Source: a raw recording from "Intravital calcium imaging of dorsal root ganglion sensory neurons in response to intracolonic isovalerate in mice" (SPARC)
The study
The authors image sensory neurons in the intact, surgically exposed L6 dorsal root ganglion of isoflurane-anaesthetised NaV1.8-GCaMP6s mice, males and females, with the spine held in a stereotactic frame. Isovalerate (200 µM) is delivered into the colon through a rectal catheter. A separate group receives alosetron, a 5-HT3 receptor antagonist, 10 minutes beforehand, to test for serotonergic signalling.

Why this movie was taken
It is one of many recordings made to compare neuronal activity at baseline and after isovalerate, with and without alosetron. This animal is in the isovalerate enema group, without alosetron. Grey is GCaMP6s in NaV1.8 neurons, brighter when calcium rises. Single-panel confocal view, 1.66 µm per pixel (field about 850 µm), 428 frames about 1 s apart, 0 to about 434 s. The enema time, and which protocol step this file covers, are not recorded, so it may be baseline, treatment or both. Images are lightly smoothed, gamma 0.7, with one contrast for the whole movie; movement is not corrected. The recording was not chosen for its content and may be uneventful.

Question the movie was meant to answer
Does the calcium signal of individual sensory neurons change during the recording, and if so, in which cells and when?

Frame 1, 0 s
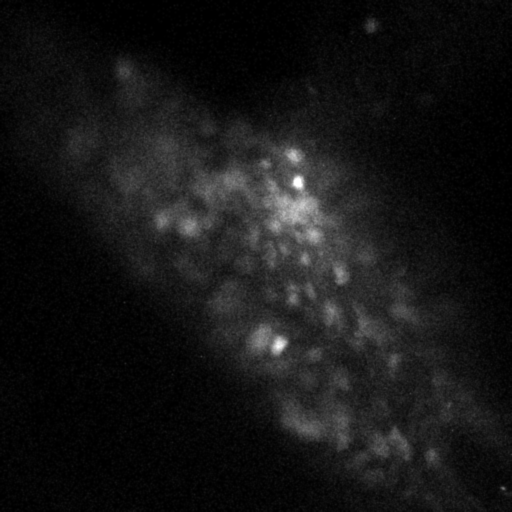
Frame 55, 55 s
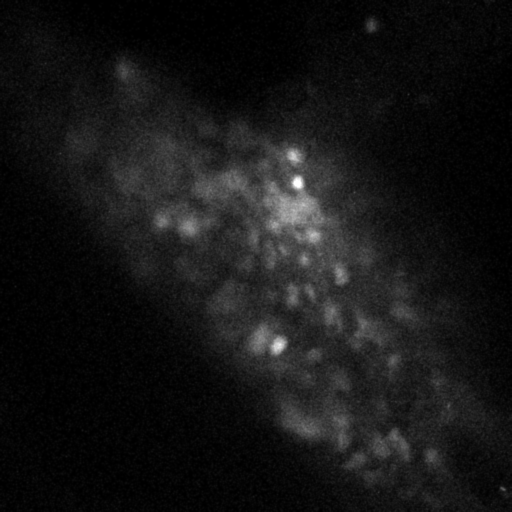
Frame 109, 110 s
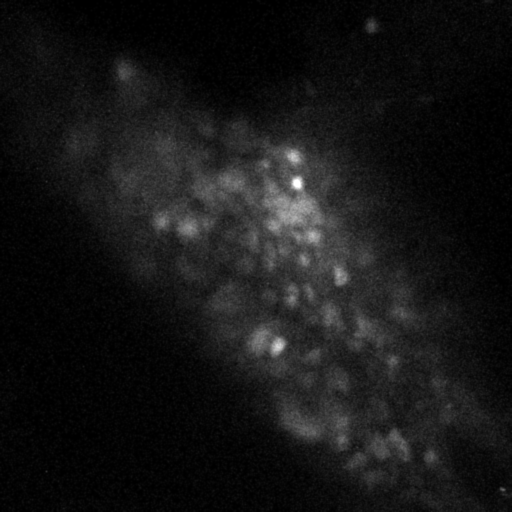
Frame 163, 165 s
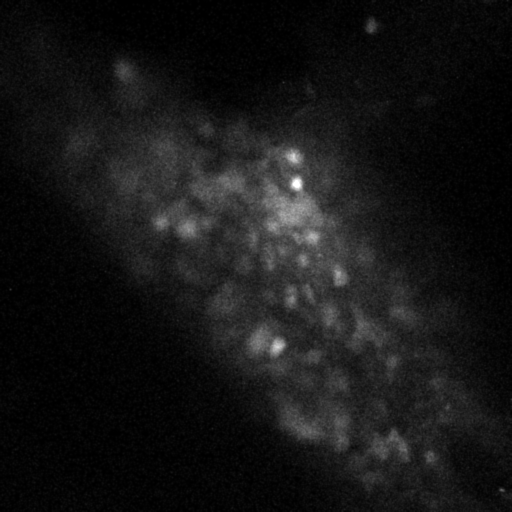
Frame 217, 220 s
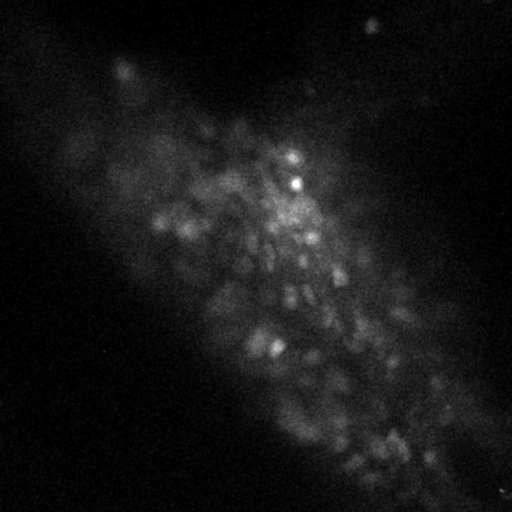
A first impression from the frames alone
A single sensory neuron cycles slowly through calcium rises for the whole recording. The notes time peaks near 6, 22, 39, 54, 66, 81, 106, 123, 135, 152, 172, 198, 218, 232, 262, 282, 292, 311, 326, 413 and 428 s. Most gaps are about 10-30 s, often 15-20 s. Neighbours do not keep step, so focus or breathing cannot easily explain it. Reporter decay of a few seconds is shorter than the cycle, so drive really waxes and wanes. The neuron may be following slow contractions of a pelvic organ, vasomotion or a muscle, or it may have an intrinsic burst oscillator. NaV1.8 afferents are usually described as silent or irregular at rest, so persistent rhythm in one cell is notable. The source is a guess.

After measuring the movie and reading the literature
A few sensory neurons pulse slowly, apparently independently
In a live anaesthetised mouse, one sensory neuron rose and fell in calcium about every 19 seconds for most of seven minutes, and seven other cells in three other female mice repeated every 17 to 44 seconds without visible synchrony, for reasons not tested.

What cannot be answered comes first: there was no nerve block, organ pressure, blood-flow or spike recording, so the cause of the rhythm is untested.

What is seen is clear. At the lower end of this L6 ganglion one elongated soma brightens and dims about 23 times in 434 s, with a blurred stretch near 340-375 s. Nearby somata stay steady, the wider surround is flat, and its signal ignores residual movement. The first reader's times were almost exactly right. The rhythm is loose, 19.2 s with CV 0.33. Alone, it beats random bursts only modestly, and some tests fail: p = 0.188 on successive-interval variability, 0.56 in the early segment. A second soma pulses near 26 s but failed the fixed rule.

The same rule found seven more cells in three of five other movies, all female, and none in two. In all, 8 of 42 repeatedly active sites pass, where bursts with a 9 s recovery predict about 1.1; that prediction did not pass through the detector and may be low. If each cell is allowed a recovery as long as its shortest interval, only 2 of 8 remain more regular than random. So most could be bursts followed by a long recovery and not true oscillators. Regularity also depends on peak threshold: the best cell, CV 0.09, becomes 0.32.

Would one squeezing organ explain it? Cells it drives should move together; none of six pairs did, in the two movies with three cyclers each. Rat bladder transients come about every 7 s. But the two main-movie somata are weakly related (p = 0.08), shared events are too few for a strong test, and separate muscle patches would look the same. I put private pacing at about 50%, organ or local muscle at 30%.

Could processing have made it? The main cell's cycles are visible in unfiltered frames, so smoothing and gamma did not create them. But sampling near 1 s hides fast spiking, the search favours 11-40 s, and ten events in 370-500 s cap the period near 45 s: the 17-44 s range is partly set by the method. The main cell was picked by a reader, and six mice were seen of 38.

The record already reports more baseline-active neurons in females. The nearest paper opened, PMC11017743, shows spontaneous DRG transients of peripheral origin; only their slow, near-regular, unsynchronised timing is left as new. Lidocaine on the nerve with organ pressure recorded would decide.

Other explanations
1. Rhythm of a pelvic organ or of local smooth-muscle patches, about 30%. For: L6 bladder fibres follow transient contractions. Against: no correlation in 0 of 6 pairs, differing periods; rat bladder transients come at 8.5/min (about 7 s) and only 10.3% of control C fibres followed. Independent patches would fit everything seen.
2. Random bursts with only a short recovery time, about 15%. For: several weak tests (0.188, 0.107, 0.56). Against: 8 sites pass against about 1.1 expected.
3. Vasomotion or local flow, focus, breathing, aliasing, about 5% together. Against: footprint of one cell, flat wide surround, shift correlations near zero in the main cell. One other cycler, JCAN-7-1-195 (210,290), correlates -0.16 and 0.12 with displacement; not tested for significance.
4. Surgical exposure or injury discharge could be why such cells exist (plausible, about 35%, overlaps with the above). Periodic discharge is known after DRG compression. Not testable here.
5. Isovalerate or enema effect: timing unknown, not testable; the rhythm is present from frame 1.

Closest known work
Nearest opened: PMC11017743 (passages read): GCaMP6s in mouse L4 DRG in vivo shows spontaneous transients, silenced by peripheral lidocaine. Same: ongoing activity in anaesthetised DRG. Differs: inflamed paw; no period or regularity in passages found. It counts against a pacemaker in the ganglion, since that activity was peripheral. Left as new: repeated near-regular intervals of tens of seconds in single cells, without visible synchrony.

PMC6625980 (passages read): 4.3% of DRG neurons active under ketamine/xylazine, 14.1% awake, transients 5.8 s. Same: sparse transients of similar length. Differs: no rhythm in passages found.

PMC3081829 (passages read): after DRG compression 21 of 53 A fibres fire periodically. Same: rhythm in single sensory neurons. Differs: injured rat A fibres, interspike intervals.

PMC5739434 (passages read): L6 bladder fibres time-locked to contractions at 8.5/min. Same: L6, slow modulation. Differs: rat, shorter period, shared organ rhythm.

PMC4565551 (passages read): uninjured mouse cutaneous C nociceptors silent, active after compression. PMC6513768, PMC9330736, PMC5106201, PMC13588332: passages read, no slow rhythm found. PMC4810069: not in the open collection, known only by citation.

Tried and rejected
Motion or breathing as cause in the main cell: rejected. Neuropil or illumination: wide ring and mean of a central ganglion area flat. Coupling of the two main-movie somata: not shown (event distance p = 0.30, correlation p = 0.08). Clock-like rhythm in the main cell: rejected (CV 0.33, spectral peaks near 24 and 16 s). Main-movie (336,282): 40 s events stop after about 200 s, not counted. JCAN-7-1-195 (266,298): regular early, stops near 230 s, not counted. Sex: one male movie only, no claim. 5-HT3: cyclers in one alosetron-group female, none in the other, and dosing per file unknown, no claim. Phase-shuffled surrogates for the autocorrelation were not run.

